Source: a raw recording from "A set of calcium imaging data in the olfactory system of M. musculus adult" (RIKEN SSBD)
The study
In vivo two-photon GCaMP imaging of the adult mouse olfactory system, from sensory neurons in the epithelium and their axon terminals to mitral/tufted cells in the bulb. The collection was made to compare activity during nasal airflow and during odors at several dilutions.

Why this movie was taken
It is one of many trials, here with increased nasal airflow (rates unknown) under artificial sniffing, one cycle per 0.6 s (inferred). It shows olfactory bulb glomeruli; the signal is inferred to come from mitral/tufted cell dendrites. GCaMP variant and mouse genotype are not given. Both panels show the same 505 x 24 µm strip, 0.66 µm per pixel. Top: gray fluorescence, fixed contrast. Bottom: dF/F against the mean of 36-41 s, with 4 µm blur: black no change, red +30%, yellow +80%, white +150% or more, blue -25%, cyan -50%. 253 frames, 0.111 s apart, each the mean of 3 scans, cover 36.0-63.9 s of a 70 s recording. Stimulus onset, about 43 s, is only inferred from other trials; its end is unknown. There is no breathing trace and no correction for motion, bleaching or detector offset, so tissue shifts can also change dF/F.

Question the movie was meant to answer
Does the calcium signal change when nasal airflow is increased, and if so where, when and in which direction?

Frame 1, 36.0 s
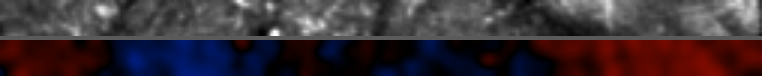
The strip crosses several olfactory glomeruli, where the axons of sensory neurons that share one odorant receptor converge and release glutamate onto mitral and tufted cell dendrites. GCaMP, here probably in those dendrites, brightens as calcium enters through glutamate receptors and voltage-gated channels. Periglomerular and short-axon cells restrain both the terminals and the dendrites, so a glomerulus can fall as well as rise. In other work, breathing-locked activity in the bulb is traced mainly to the pressure sensitivity of olfactory sensory neurons [PMC8007577], so airflow alone can drive the bulb. Stronger airflow should test whether that drive excites or suppresses each glomerulus.

The bulb is now in its baseline period, about 7 s before the inferred onset, but it is not silent. Textured neuropil with a few bright spots, perhaps cell bodies or thick dendrites, fills the strip. A stretch about 140 µm long at one end sits about 11% above its own baseline mean, the 65 µm at the opposite end about 7% above, and a domain about 90 µm wide next to the latter about 7% below. These patches are about glomerular in size, so neighboring glomeruli probably differ in ongoing activity or in phase within the 0.6 s sniff cycle. One frame cannot separate that from slow drift or tissue movement.

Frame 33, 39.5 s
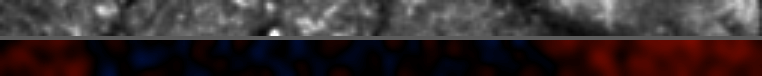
Before the inferred onset, glomeruli at both ends of the strip follow the 0.6 s artificial sniff, with a crest and a trough in every cycle. The larger end, about 140 µm, swings from about 11% above to 12% below its mean, and the 65 µm at the other end by about 7% each way. Each airflow pulse probably excites sensory terminals, and dendritic calcium then decays before the next pulse.

One glomerulus opposes them. The domain of about 95 µm between the larger end and the dark gap swings by only about 4% but crests while the ends are low. In other work, inhaling clean air suppresses some tufted, mitral and even sensory neurons [PMC6597857], so this glomerulus may be inhibited by each inhalation or excited later in the cycle. The central glomerulus is weakly modulated, and its neighbor hardly at all. That neighbor's low level in the first frame recovered within about 0.4 s, so it was not stable suppression.

The neuropil keeps its position and phase changes abruptly at glomerular borders, which argues against sideways movement, though axial shifts remain possible.

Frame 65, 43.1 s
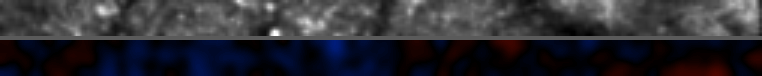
Glomeruli at the two ends of the strip keep cycling together, with no airflow response yet at the inferred onset. The larger end completes six more sniffs, cresting 8-11% above baseline and falling 11-14% below, and the smaller end does the same at about half that size. Each rise takes about 0.2-0.3 s, as expected if inhaled air excites sensory terminals and calcium then enters the dendrites. The smaller end leads the larger by only about 0.01 s on average, so the sniff reaches both almost at once. Slow drift would not produce this rhythm.

The level at 43.1 s is therefore sniff phase, not suppression. The central glomerulus has slipped to about 4% below baseline averaged over a sniff by 43 s, while its neighbor and the glomerulus beyond the dark gap stay within about 2%. Local inhibition is possible, but the dip is shallow and similar in size to earlier spontaneous wandering, so it is not yet evidence of a response.

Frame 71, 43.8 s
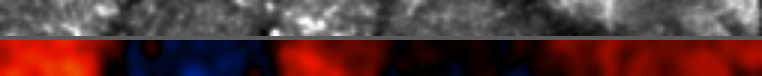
The first airflow response appears, and it is excitatory and strongest in particular glomeruli. In the inhalation that starts near 43.6 s, the smaller end domain climbs from about 4% below baseline to 31% above within about 0.2 s, some four times its earlier crests. The central domain, about 70 µm wide, which had been only weakly modulated, goes from roughly 10% below to 17% above and is still rising. Stronger inhaled flow has probably driven more glutamate release from their sensory terminals, through mechanical sensitivity or trace odor in the air. One inhalation cannot yet establish a sustained change.

The larger end rises in the same frames, from 13% below baseline to 15% above, slightly beyond any earlier crest, so it may respond too. The two ends rise together within one frame, with no visible lead. The domain between the two strong responders turns the other way, from slightly above baseline to about 4% below, while the one beyond the dark gap stays near baseline. Neuropil landmarks hold still, which argues against tissue movement.

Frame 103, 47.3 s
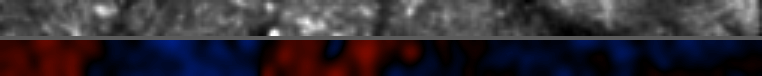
The increased airflow drives a mixed, glomerulus-specific response that adapts over successive sniffs. The smaller end domain crests at 41% at 43.9 s, 38% at 44.4 s and 26% at 45.0 s, then settles at crests of 12-17%; averaged over the sniff it falls from 28% to about 5%. The central domain crests at 33% and keeps more of its response, its sniff average falling from 26% to about 12%. Adaptation of sensory neurons or presynaptic inhibition of their terminals could explain both declines. The early shared peak followed by a lower level across many sniffs supports a real airflow response rather than one strong inhalation.

The larger end also responds, briefly: its crests reach 18% for two sniffs and its sniff average rises about 6% before returning near baseline by 46 s.

Between the central and smaller end domains, a glomerulus about 90 µm wide falls to about 9% below baseline by 45 s and is still about 5% below at 47.3 s. Short-axon cells activated by other glomeruli probably inhibit it, a connection known from other work [PMC6565375], although reduced sensory drive is also possible. Opposite signs in adjacent domains, with stable landmarks, argue against bleaching or movement.

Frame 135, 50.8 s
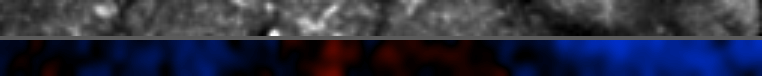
The airflow response settles into a lower, sustained state. The smaller end domain still crests at 13-15% in each sniff, about twice its pre-onset crests, and averages about 5% above baseline without further decline. The central domain averages about 8-10%, with crests of 11-18%. After the strong first inhalations, sensory neurons have probably adapted to a steady but still raised drive rather than lost it.

The inhibited neighbor stays about 5-6% below baseline through both crests and troughs, favoring sustained inhibition or reduced drive.

The larger end shows no such plateau. It swings from about 10% above baseline to 14% below, as it did before the onset, so its dips at 49.6 and 50.8 s are ordinary troughs between inhalations and not suppression. On the central domain's other side, the glomerulus beyond the dark gap keeps opposing the ends by about 4%. Its dendrites may peak later in the sniff, or be released from inhibition; sniff-locked axial movement is also possible.

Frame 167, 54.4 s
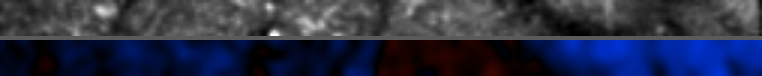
The smaller end's response to airflow persists, while the central domain's runs down. The smaller end still crests at 16-17% in every sniff and averages 7-8% above baseline. The central dendrites average about 9% through 52.3 s, then about 4% at 53 s and 2% by 54 s, although each inhalation still lifts them to 5-9%. Sensory adaptation or growing local inhibition would fit, because the smaller end shows that the airflow drive has not stopped.

An oblique process within the central glomerulus brightens on its own between about 51.0 and 52.4 s. It reaches about 30% at 51.6 s, when the surrounding dendrites crest near 15%, and stands out again at 53.4 s. A burst in one mitral or tufted cell could add this calcium; a small axial shift is the alternative.

The inhibited neighbor stays about 5% down. Because its dip outlasts most of the central excitation, lateral inhibition from that domain is probably not the whole cause.

The larger end keeps its usual swing, but the smaller end now leads it by about 0.03 s, against about 0.01 s before the onset, so stronger airflow may shift timing as well as level.

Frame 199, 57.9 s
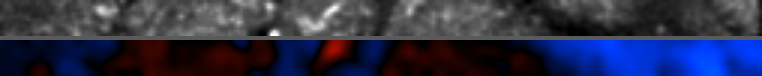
Several glomeruli change level together near 55.8 s, most simply because the increased airflow ends. The smaller end, still cresting at 18% at 55.3 s, crests at only 9% and then 6% in the next two sniffs, and its sniff average drops from about 7% above baseline to just below it. At the same time the larger end sinks by about 10%, from an average near 4% below baseline to 14% below by 56.5 s, with crests below baseline and troughs of 23%. The long-depressed neighbor rises, crossing baseline by 56.5 s and reaching about 5% above by 57.8 s. Loss of sensory drive, with adaptation left over from the stronger flow, could lower the ends, while waning inhibition would release the neighbor. In a companion odor trial of the same glomeruli, activity also changes abruptly near 55.6 s, which supports a stimulus end here. Opposite signs and stable landmarks argue against bleaching or sideways movement.

Within the central glomerulus, the oblique process becomes active again from 56.0 s and holds at about 25-30% in crests and troughs alike, while the dendrites around it stay within about 7% of baseline. Calcium entry, perhaps from sustained firing in one mitral or tufted cell, is likelier than movement; a small axial shift remains possible.

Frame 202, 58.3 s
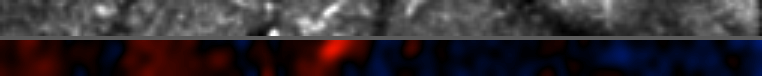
The sniff cycle is caught directly here: another inhalation probably excites both ends of the strip. The larger end domain is 20% below baseline at 58.0 s, recovers to 5% below by 58.1 s, and is about 3% below at 58.3 s. Such rapid recovery marks most of the dip as a sniff trough. Yet its crest stays below baseline, so the lowered level that began near 55.8 s persists beneath the sniff rhythm, through reduced drive or lingering inhibition.

The smaller end domain rises to about 4% above baseline, close to its pre-onset crests. Dendrites around the active central process rise slightly too, and the process reaches about 30%, suggesting sniff drive added to its sustained calcium.

The glomerulus beyond the dark gap instead falls from about +4% to slightly below baseline. Feedforward inhibition or a later sniff phase fits; landmarks hold sideways, but sniff-locked axial movement remains possible. The formerly depressed neighbor stays about 4-5% above baseline throughout.

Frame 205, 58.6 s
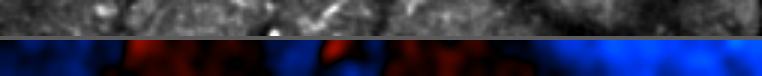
The inhalation-driven calcium now decays at both ends of the strip, completing the sniff cycle. The smaller end domain falls from about 4% above baseline to 7% below, and the larger from about 3% below to 22% below, both by 58.6 s. The larger domain's crest in this sniff stayed below its early baseline, so its deep trough combines an ordinary sniff swing with the lowered level that began near 55.8 s.

Dendrites around the active central process also drop, to about 8% below baseline, while the process stays about 20-25% up, supporting sustained calcium in one branch beneath a sniff-driven component. The glomerulus beyond the dark gap instead recovers to about +4%, repeating its opposition to the ends, as release from inhibition or a later sniff phase would produce. The formerly depressed neighbor holds at +4-5%, so its recovery is not tied to one phase. Lateral position is stable, but sniff-locked axial movement could contribute to these opposing changes.

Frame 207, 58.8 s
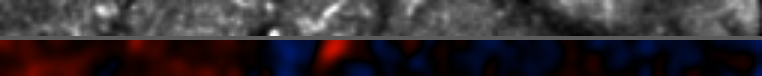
The next inhalation probably excites both ends of the strip, about 0.6 s after the last rise. The larger end domain recovers from 22% below baseline to 10% below by 58.7 s and to near baseline by 58.8 s, close to its previous crest rather than its early peaks. That repeat supports a sniff-driven calcium component on top of a lowered level. The smaller end domain is at baseline at 58.7 s and about 7% above it at 58.8 s, matching its crests before the onset, so it still takes part in each sniff.

The glomerulus beyond the dark gap stays slightly positive at 58.7 s, then slips just below baseline. Its fall follows the start of the ends' rise, as delayed feedforward inhibition would predict, although a later sniff phase also fits. The active central process climbs back to about 25%, while surrounding dendrites recover from 8% to 3% below baseline, so calcium remains compartmentalized there. Such fast, repeated swings could still include sniff-locked axial movement.

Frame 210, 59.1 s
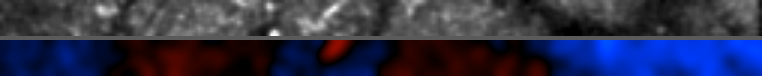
Calcium at both ends of the strip falls again after the inhalation crest, in another sniff-locked swing. The smaller end domain is near 2% at 58.9 s and 8% below baseline by 59.1 s. The larger goes from 4% below at 58.9 s to 20% below at 59.1 s, one sniff after its previous low. Sensory drive has probably paused between inhalations, letting dendritic calcium clear.

That drop takes about 0.3 s, fast for slower GCaMP variants, and dims bright neuropil and part of the adjoining dark band together, so sniff-locked axial movement may contribute. Against movement of the whole field, two compact bright bodies at glomerular borders have changed by only about 2% with the sniff.

The glomerulus beyond the dark gap turns about 4% positive by 59.1 s, again opposing the ends. The formerly depressed neighbor stays at +5-7%, showing little sniff modulation. The active central process slips to about 20% as surrounding dendrites fall to about 6% below baseline, so its sustained calcium still rides on a sniff-locked component.

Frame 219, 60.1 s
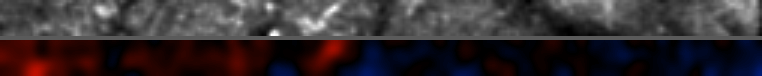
Two more inhalations probably drive both ends of the strip, with crests near 59.5 and 60.0 s, again 0.6 s apart. The larger end domain rises from 20% below baseline to near it, falls back to 20% below by 59.8 s, and recovers to about 4% above at 60.0 s. That crest is the first clearly above baseline since its level fell near 55.8 s, so its drive may be starting to recover.

The smaller end domain crests at about 8% at 59.5 s and 11% at 60.0 s, against 7% at 58.8 s. Within it, a spot about 15 µm wide reaches roughly 13% by 59.8 s, while its surroundings remain low, then exceeds 20% with the wider rise, as it also did near 57.6 s. One dendrite or cell body probably fires early, since whole-field movement would not favor so small a spot.

The formerly depressed neighbor peaks briefly near 10% at 59.7 s, as both ends fall. The glomerulus beyond the dark gap again opposes the ends, and the active central process stays near 20%, fluctuating with each sniff.

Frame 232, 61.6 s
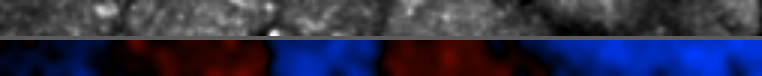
The branch in the central glomerulus ends its roughly 4-s calcium elevation, and the surrounding dendrites sink below baseline. The process falls from about 20% at 60.1 s to 11% at 60.4 s and no longer stands out by 60.8 s. It stays low through the 60.6 s inhalation crest, so this is more than a sniff trough. Firing in that cell has probably stopped, letting calcium clear. By 61.6 s the whole glomerulus is about 13% down, deeper than the 3% at the matching phase at 60.4 s, so inhibition or reduced drive is likely. The process remains visible in place, though an axial shift could also dim it.

The ends keep cycling, with troughs at 60.4, 61.0 and 61.6 s. The larger end crests at about +4% at 60.6 s and +6% at 61.2 s, so its crests again exceed baseline sniff after sniff and its level is recovering from the fall near 55.8 s. The glomerulus beyond the dark gap again peaks during those troughs, at 5-7%. The formerly depressed neighbor stays about 3-6% up, now opposite to the central glomerulus, reversing their relationship soon after the onset.

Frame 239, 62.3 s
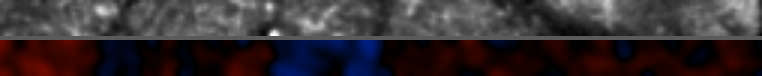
The ends of the strip go through one full sniff cycle and start another, while the central glomerulus barely follows the rhythm. The larger end domain rises from 17% below baseline to about 6% above at 61.8 s, returns to 15% below by 62.1 s and is just positive again at 62.3 s. Both crests and troughs are higher than in the first sniffs after 56 s, so its average level has recovered, from about 14% below baseline to 5% below, rather than the swing widening. Returning drive or fading inhibition could explain this.

The smaller end domain reaches about 8% by 62.3 s, near its pre-onset crests. The larger domain's fall takes about 0.3 s, while the glomerulus beyond the dark gap rises to about 9%, its largest swing so far. Sniff-locked axial movement may contribute.

The central dendrites stay about 6-10% down through both crests, favoring sustained inhibition or lost sensory drive. Their formerly depressed neighbor stays mostly positive, becoming patchier at 62.3 s.

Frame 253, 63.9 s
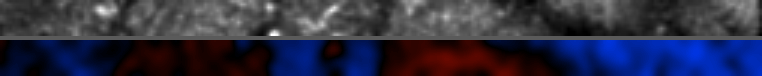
The dendritic branch in the central glomerulus becomes active again, briefly, while its surroundings stay mostly below baseline. It climbs from near baseline at 62.5 s to about 19% at 62.9 s, then falls to roughly 6% by 63.9 s, as the flanking dendrites range from 10% below to just above baseline. The pause at 60.8 s was therefore not the end of its activity. Because the inhalation crest near 62.4 s did not raise it, a separate burst in one mitral or tufted cell is likelier than sniff-locked movement, though a small axial shift remains possible.

Both ends keep cycling. The larger reaches troughs of about 15-17% below baseline at 62.8, 63.4 and 63.9 s, with crests slightly above it between. The glomerulus beyond the dark gap rises 6-7% in each trough, so delayed inhibition, a later sniff phase and axial movement remain unresolved.

Overall, increased airflow most plausibly caused the early excitation from 43.6 s, the smaller end's plateau and the neighbor's suppression, and its probable end near 55.6 s the joint fall of both ends and the neighbor's release. The neighbor, still about 3% positive, has not returned to its suppressed level. The branch bursts cannot be tied to airflow.

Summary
Inhaled air excites sensory axons in each glomerulus, and glutamate release raises calcium, here probably in mitral/tufted dendrites, while local interneurons restrain both. Before onset, glomeruli at both ends of the strip already cycled with the 0.6 s sniff, the larger by about 11% each way and the smaller by 7%, and the glomerulus beyond the dark gap cycled weakly in opposition. From 43.6 s the smaller end rose to 41% and the central glomerulus to 33%, with a brief, smaller rise in the larger end. Both strong responses declined within about 2 s. The smaller end then kept a plateau of 5-8% until about 55.5 s; the central response ran down to about 2% by 54 s. The glomerulus between them fell to 9% below baseline and stayed about 5% down. Near 55.8 s the smaller end lost its plateau, the larger end sank by a further 10%, and the neighbor began rising to about 5% above baseline. The larger end then slowly recovered. One process in the central glomerulus was active at about 51-52.4, 56-60.3 and 62.7-63.5 s, while its surroundings ended below baseline. Neuropil stayed laterally stable, but sniff-locked axial movement was not excluded.

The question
Yes in this trial, most likely, with a sign that depends on the glomerulus. Calcium rises from 43.6 s in the central and smaller end domains (43.8 s) and briefly in the larger end, and falls in the neighbor (47.3 s shows the mixed pattern). The smaller end stays raised for about 12 s. The joint change near 55.8 s, between 54.4 and 57.9 s, probably marks the return of airflow to its earlier rate: the smaller end falls to its old level, the larger end undershoots and the neighbor is released. An odor trial of the same glomeruli changes near 43.6 and 55.6 s, which supports this window. Sniff-by-sniff troughs (59.1, 63.9 s) are present before the stimulus too and are not responses. The branch activity (58.3 s) cannot be assigned to airflow. Stimulus times are inferred, and this is one airflow trial without a breathing trace.

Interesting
1. When airflow probably returns to its earlier rate, the larger end undershoots by about 10% although it had shown no lasting rise (compare 54.4 and 57.9 s). Adaptation left over from stronger flow, or inhibition released late, could cause it. Fairly sure of the change, unsure of the cause. Trials with recorded flow steps, and imaging of sensory terminals, would test it.

2. One process stays active for about 4 s while neighboring dendrites follow the sniff or fall below baseline (58.3, 59.1 s). This could be a burst in one mitral or tufted cell, or local dendritic calcium. Moderately sure it is activity; it is also active at times in the odor trial. Sparse labeling with volumetric imaging or patch recording would test this.

3. The glomerulus beyond the dark gap rises as the ends fall (59.1, 63.9 s), throughout the movie. Clean-air inhalation suppresses some tufted, mitral and sensory neurons in other work [PMC6597857], so suppression by each inhalation or a later phase could separate glomeruli in time. Its swing shrinks during the odor trial while the smaller end's does not, which favors activity over axial movement without excluding it. A calcium-insensitive reference fluorophore, a breathing trace and local inhibitory blockade would distinguish these.

